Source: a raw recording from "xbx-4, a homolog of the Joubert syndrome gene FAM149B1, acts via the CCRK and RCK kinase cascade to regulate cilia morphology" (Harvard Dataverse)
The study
The authors study XBX-4, the C. elegans homolog of the Joubert syndrome protein FAM149B1, in sensory cilia, and its relation to DYF-18, the worm CCRK kinase. They filmed GFP-tagged XBX-4 in live wild-type and dyf-18 mutant worms, in AWA, amphid and phasmid neurons, to make kymographs and measure particle velocities where possible.

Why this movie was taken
It is one recording of many, from the AWA dyf-18(ok200) set. All recordings were deposited, including those filed as not moving or discarded, so movement should not be assumed. The field is the head of a live worm at the cilia of the AWA olfactory neuron. Grey is XBX-4::GFP (488 nm), expressed from a gpa-4-derived AWA promoter (promoter and tag order inferred from the file name); dendrites and tissue autofluorescence may also show. Single plane, one panel, 512 x 512 px, 0.133 µm per pixel; 278 frames, 0.302 s apart, 0 to 83.7 s. Each frame averages three raw frames taken 100.7 ms apart. Smoothed, fixed contrast, gamma 0.5; the brightest spots may clip; no bleach correction. Probably motion-aligned by the authors, so shifting black edges and whole-image jumps or rotations can be artefacts. No stimulus recorded; age, immobilisation and orientation unknown.

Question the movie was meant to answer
Where is XBX-4::GFP in AWA cilia of a dyf-18 mutant, and does any of it move along them, in which direction and how fast?

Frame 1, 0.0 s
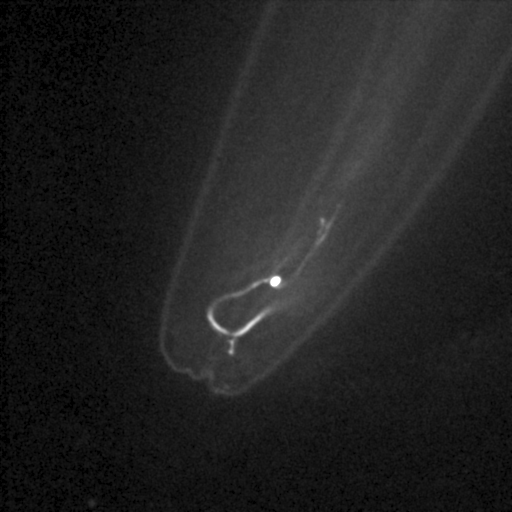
The sensory ending of an AWA olfactory neuron fills this view: a dendrite reaches the nose and carries a cilium whose axoneme supports odour-receptor membrane. Normally intraflagellar transport (IFT), kinesins outward and dynein back, supplies this cilium, and AWA builds it into a branched arbor. In other work, loss of the CCRK kinase DYF-18 left AWA cilia greatly elongated and short of branches, with altered axonemal microtubules and IFT motor localization. The movie asks where XBX-4::GFP sits in such a cilium and whether any of it travels.

XBX-4 is already inside a process that is probably the mutant cilium. It labels a long, curved filament, roughly 20 µm, that bends back behind the nose and bears only one short, knobbed spur, which fits poor branching. The label is fairly continuous, so moving particles may be hard to separate from resident protein. XBX-4 is most concentrated in a spot at one end of the loop, while the other arm fades, probably out of the focal plane. The spot could be the ciliary base or a tip that has folded back; this frame cannot decide, so direction is still undefined. A fainter, forked process farther back could be dendrite or part of the partner AWA. A single frame says nothing yet about movement.

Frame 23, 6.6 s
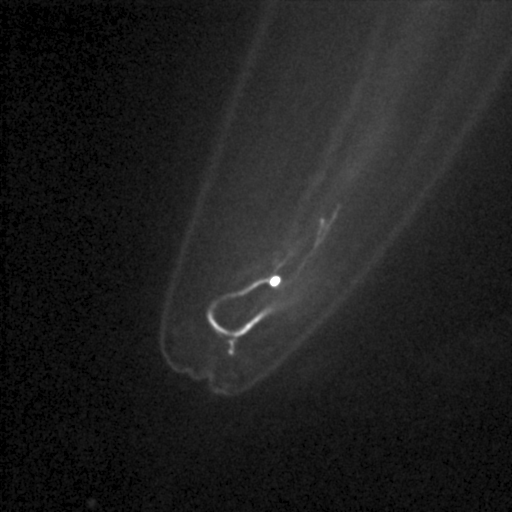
XBX-4 is already travelling through the mutant cilium. Small enrichments run along the labelled loop one after another, all the same way: from the fading arm, around the bend and toward the large accumulation. They cover about 0.7 µm/s through the fading arm and bend, about 0.85 µm/s along the next arm, and about 1.4 µm/s over the last few micrometres. XBX-4 therefore probably rides IFT-like trains above a continuous resident label, and because entry and exit nearly balance, the overall distribution barely changes. No run in the opposite direction can be followed, though dim ones are not excluded.

The speeding-up suggests a direction. In C. elegans cilia slow kinesin-II (about 0.5 µm/s) carries trains near the base and faster OSM-3 (about 1.3 µm/s) takes over toward the tip [PMC9454703]. If that applies here, this traffic is anterograde and the ciliary base lies beyond the fading arm. The thin processes behind the accumulation carry XBX-4 too: one strong train runs rearward along the forked process at about 1.8 µm/s, and others enter the fainter process, which helps make it clearer.

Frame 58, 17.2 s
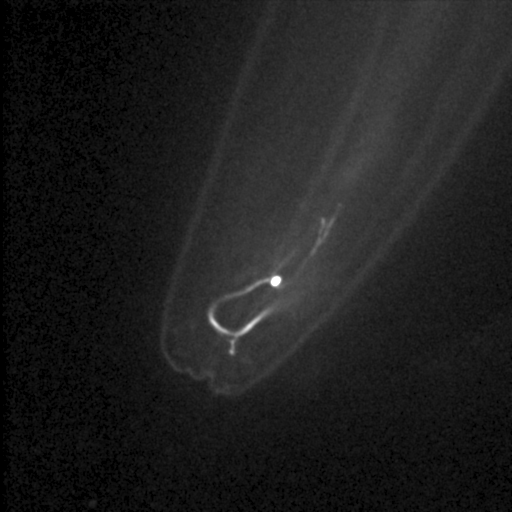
XBX-4 trains keep flowing through the mutant cilium in one direction, from the fading arm around the bend and into the accumulation, while the resident label beneath them holds its pattern. Their speeds repeat those seen before: about 0.7 µm/s around the bend, rising to about 1.6 µm/s just before the accumulation. A steady distribution over 17 s thus reflects continuing traffic with nearly balanced entry and exit, not a still pool. The accumulation may be clipped, so modest gain there would not show.

The forked process shows that delivery is uneven. After a gap of several seconds, XBX-4 runs set out along it between about 9 and 15 s, all leading away from the nose at about 1.8 µm/s and reaching well down the fork. A process this thin, carrying runs this fast, is more likely a distal part of a cilium than a dendrite. The knobbed spur now joins the filament without the dim gap seen earlier, which supports its being a short side branch, though slight refocusing could close the gap.

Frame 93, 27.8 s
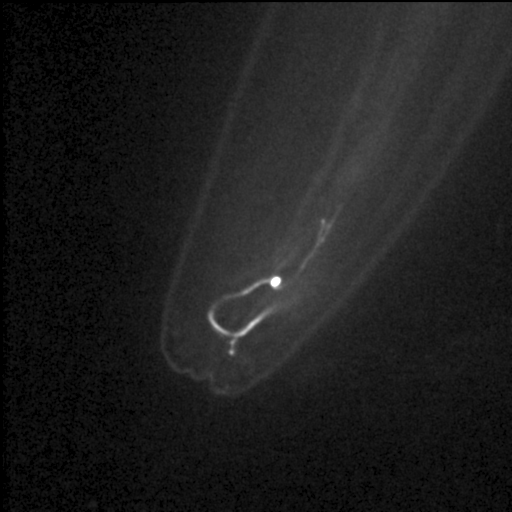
A large XBX-4 train is on its way to the accumulation. It rounds the bend at about 20 s, and by 27.8 s it is the bright patch about 4-5 µm short of the accumulation, within a file of smaller trains going the same way. The uneven label of this arm is therefore mostly cargo in transit, at about 0.8 µm/s here and about 1.6 µm/s nearer the accumulation. The bend is slightly dimmer overall, which bleaching explains best, since the whole loop loses signal gradually and traffic continues through it. The beads of the side branch stay where they are, so they behave as local enrichments.

XBX-4 also enters the forked process again after a quiet spell. Runs leave from beside the accumulation at about 24 and 26 s and move rearward at about 1.8 µm/s, which makes the near part of this process visible closer to the accumulation. Arriving protein accounts for this at least as well as refocusing. Whether the fork belongs to this cilium or to the partner AWA is still open.

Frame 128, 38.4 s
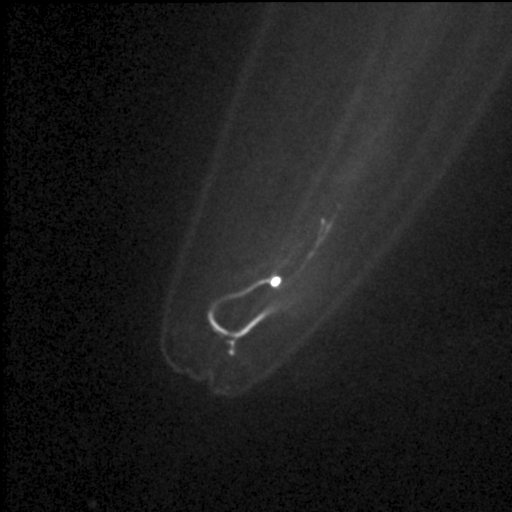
The large XBX-4 train reaches the accumulation. The patch a few micrometres away at 27.8 s moves steadily along the arm and merges with the accumulation by about 31.4 s, averaging roughly 0.9 µm/s. A second strong train follows and arrives at about 38 s. The brief patches in this arm are thus successive trains on one track, all travelling the same way. No visible growth of the accumulation follows, because it is clipped or because material leaves it as fast as it comes.

XBX-4 may not stop there. Runs set out rearward along the forked process at about 29, 33.5 and 36 s at about 1.8 µm/s, one of them shortly after the large train arrives, and weaker runs cross the faint process beside the accumulation. The changing visibility of these two processes is explained at least partly by passing cargo, so it is poor evidence for two depths. If the trains are anterograde, both processes are more likely distal continuations than dendrites. The side branch again shows a dim gap at its junction, and its near knob looks like a small crossbar.

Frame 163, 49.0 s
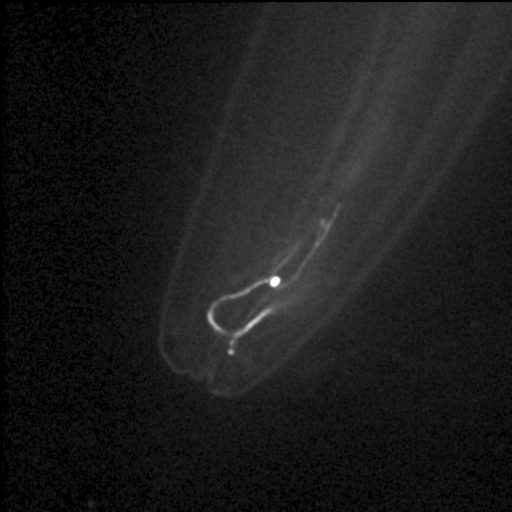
XBX-4 traffic continues through the mutant cilium while a sudden change alters which parts of the ending are in focus. At about 43 s, within about a frame, the bend dims beside the branch junction while the end bead of the branch, the arm leading to the accumulation, the rear of the fading arm and the processes behind the loop brighten together. Such a joint step in separate places is a tilt or depth shift. The runs themselves carry on across it: toward the accumulation at about 0.7-0.9 µm/s in the loop and about 1.2 µm/s near its end, and rearward in the forked process at about 1.8 µm/s.

The new plane clarifies the anatomy. The branch meets the filament, favouring a real junction. The faint process runs straight to the accumulation and now shows frequent rearward runs, while the forked one curves close beneath it. Both are thin and both carry XBX-4 away from the loop, so they look like distal ciliary processes leaving the same place. A very faint strand inside the loop, alongside the fading arm, could be another thin process, but no train can be followed in it.

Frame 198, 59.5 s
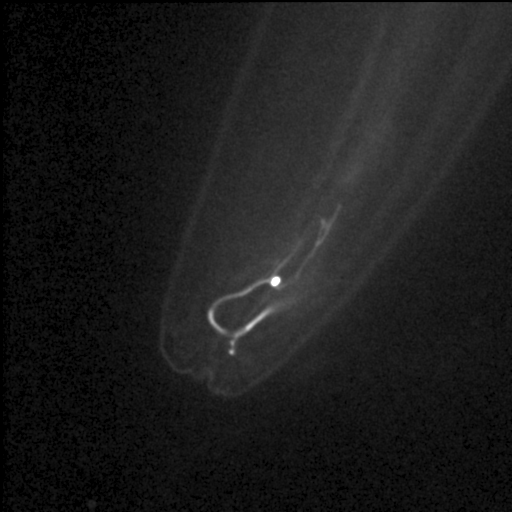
XBX-4 trains keep moving toward the accumulation, and the compact bright patch now in the arm beyond the branch is one of them. It sits just short of the junction and belongs to a file of trains moving through this arm and the bend at about 0.7 µm/s. Those nearer the accumulation run faster, about 0.8 and then 1.7 µm/s. The steady overall pattern is thus kept up by flow, with a new train entering the bend every few seconds.

Beyond the accumulation the two rear processes are served unequally. The faint process carries a rapid succession of rearward runs at about 2 µm/s, while the forked one shows one clear run, leaving at about 51 s. The short tail on the far side of the accumulation lies on the path along which runs enter the fork. These processes therefore look more like distal continuations than dendrites. The branch resolves into two beads that stay put, which suggests local XBX-4 concentrations or swellings. The fork looks like two strands that rejoin, perhaps only by overlapping.

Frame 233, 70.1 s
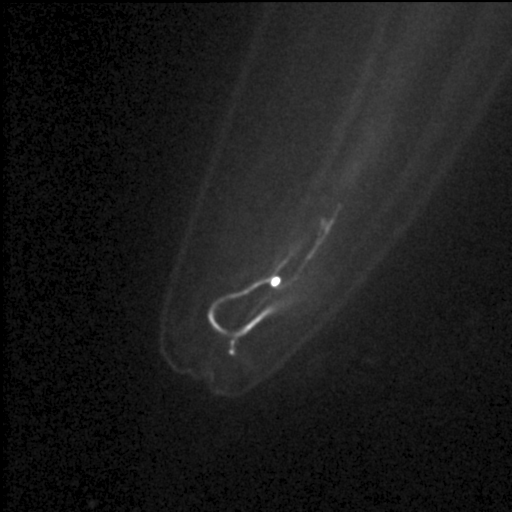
XBX-4 keeps arriving at the accumulation, and the compact patch near the branch junction at 59.5 s can be followed as a train. It passes the junction, rounds the bend and is about 8 µm from the accumulation by 70 s, having covered about 7 µm at 0.7 µm/s. The arm it left looks more even because its cargo moved on. Other trains follow the same path and speed up to about 1.7 µm/s just before the accumulation.

Traffic into the forked process becomes frequent. Runs leave from beside the accumulation at about 61, 64, 65, 67 and 69 s and travel rearward at about 1.8 µm/s to the far end of its longer strand. This is stronger evidence that the fork is a transport track in a cilium and not a dendrite, though which cilium is uncertain. The thin strand inside the loop is clearer, running alongside the brighter arm from beneath the accumulation toward the branch region. It may be another ciliary process or part of the partner AWA, but no train can be followed in it, so a continuous path from it into the fork is unsupported.

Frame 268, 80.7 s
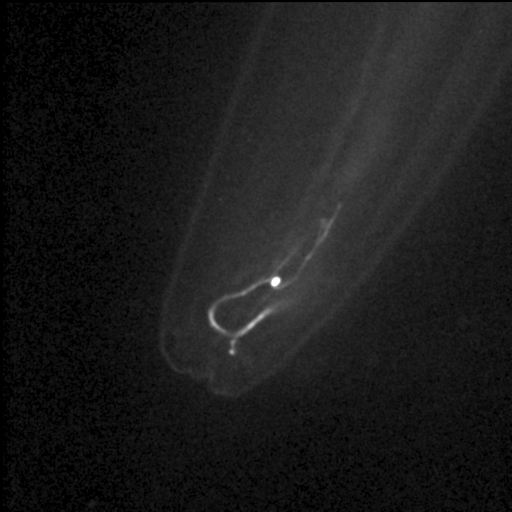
XBX-4 trains are still being delivered to the accumulation at nearly 81 s. The small patch about 4-5 µm from it is one of them: it can be traced along this arm over the preceding seconds, at about 0.8 µm/s. Uneven label in the arm beyond the branch is the same traffic farther upstream, moving at 0.7 µm/s. The accumulation, the bend and the two-beaded branch keep their places, so the cilium combines a resident pool with a steady one-way stream. Opposite runs still cannot be followed, and XBX-4 may return too dimly or diffusely to see.

The forked process now curves without a visible gap to the accumulation's rear edge. This join appears as further XBX-4 runs set off into the fork, following others at about 74, 76 and 78.5 s, all rearward at about 1.8 µm/s, so passing cargo probably fills the gap. The fork therefore reaches the place where the accumulation lies, and its traffic leads away from there. If transport is anterograde, it is a distal process and not the dendrite. Overlap of separate cilia remains possible in this single plane.

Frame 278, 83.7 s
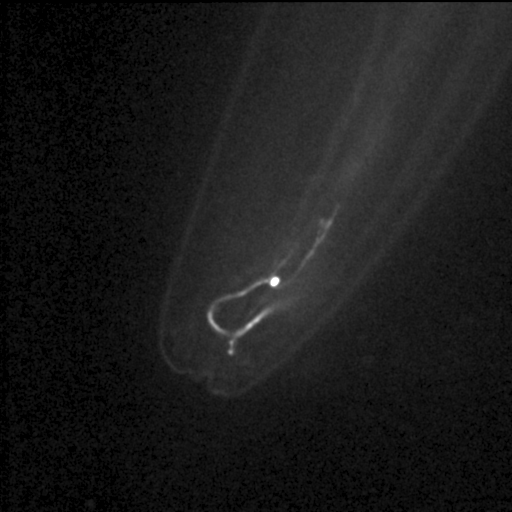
XBX-4 ends the recording as it began, streaming one way through the mutant cilium over a resident label. The train that was 4-5 µm from the accumulation at 80.7 s has moved to within about 2.5 µm of it. The patch now near 5 µm is the next one, which was about 7.4 µm away 3 s earlier. Seen only at those two moments, the pair looks like a single fixed spot, but both trains moved about 2.4 µm, close to 0.8 µm/s. Trains around the bend keep to 0.7 µm/s, and those in the forked process run rearward at about 1.8 µm/s.

The forked process no longer joins the accumulation visibly, as expected once a run has passed through its near end, although a small focus change could add to this. The accumulation therefore sits where the loop and the rear processes meet, and the speed-up along the way favours a distal site over the ciliary base. No base or dendrite is in view to settle this.

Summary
The AWA olfactory neuron detects odours through a cilium at the end of its dendrite, built and supplied by IFT. In other work, loss of DYF-18 elongates cilia and alters AWA cilium shape and microtubules [PMC9391949, PMC9454703]. Here XBX-4 fills a curved process, probably this cilium, visible for about 20 µm and bearing one short branch, with a large accumulation at one end of the loop.

Over this resident label, XBX-4 moved in trains throughout 0-83.7 s. They ran from the fading arm, around the bend and toward the accumulation, at 0.67 ± 0.05 µm/s before the bend, about 0.8 µm/s in the next arm and about 1.4 µm/s over the last few micrometres. Two thin processes behind the accumulation carried XBX-4 rearward, away from the loop, at about 1.8 µm/s. The overall pattern stayed steady because flow was nearly balanced. Signal declined gradually, probably by bleaching. At about 43 s a tilt or focus shift changed sharpness in several places at once, but transport continued across it.

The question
For location, XBX-4 lies along the probable cilium, in its beaded branch, in a dominant accumulation and in two thin rear processes.

For movement, the answer is yes. Trains passed the bend about every 3-4 s and were more frequent near the accumulation. No opposite runs could be followed in the loop or fork, though dim ones are not excluded. The direction is firm relative to the accumulation; calling it anterograde is an inference. Trains speed up along the path, as when OSM-3 (about 1.3 µm/s) takes over from kinesin-II (about 0.5 µm/s) in other C. elegans cilia [PMC9454703]. The base would then lie out of focus beyond the fading arm. Retrograde transport toward a base at the accumulation is less likely but not excluded. Another recording of this mutant also shows runs toward its large spot.

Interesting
1. Trains keep reaching a large accumulation that does not visibly grow. It could be distal material that fails to turn around: loss of RCK or CCRK kinases leaves IFT proteins at tips in other systems [PMC9454703]. Clipping hides changes in amount. A transition-zone marker such as MKS-5 would locate the base, and FRAP would measure turnover.

2. Some XBX-4 may pass the accumulation. Runs near the end of the loop tend to be followed about 2.4 s later by runs in the faint rear process about 5 µm on, more clearly before 43 s than after. For the forked process the link is weaker. Either the cilium continues backward and divides, or separate AWA cilia overlap. Photoactivating XBX-4 at the bend would tell.

3. Trains speed up almost threefold, from 0.7 to 1.8 µm/s, between the fading arm and the rear processes. A motor handover is the likely cause, though the last value exceeds the usual OSM-3 speed and altered microtubules could contribute. Imaging KAP-1 and OSM-3 with XBX-4 would test this. The side branch, by contrast, keeps two fixed beads, perhaps swellings or a stalled arbor branch.

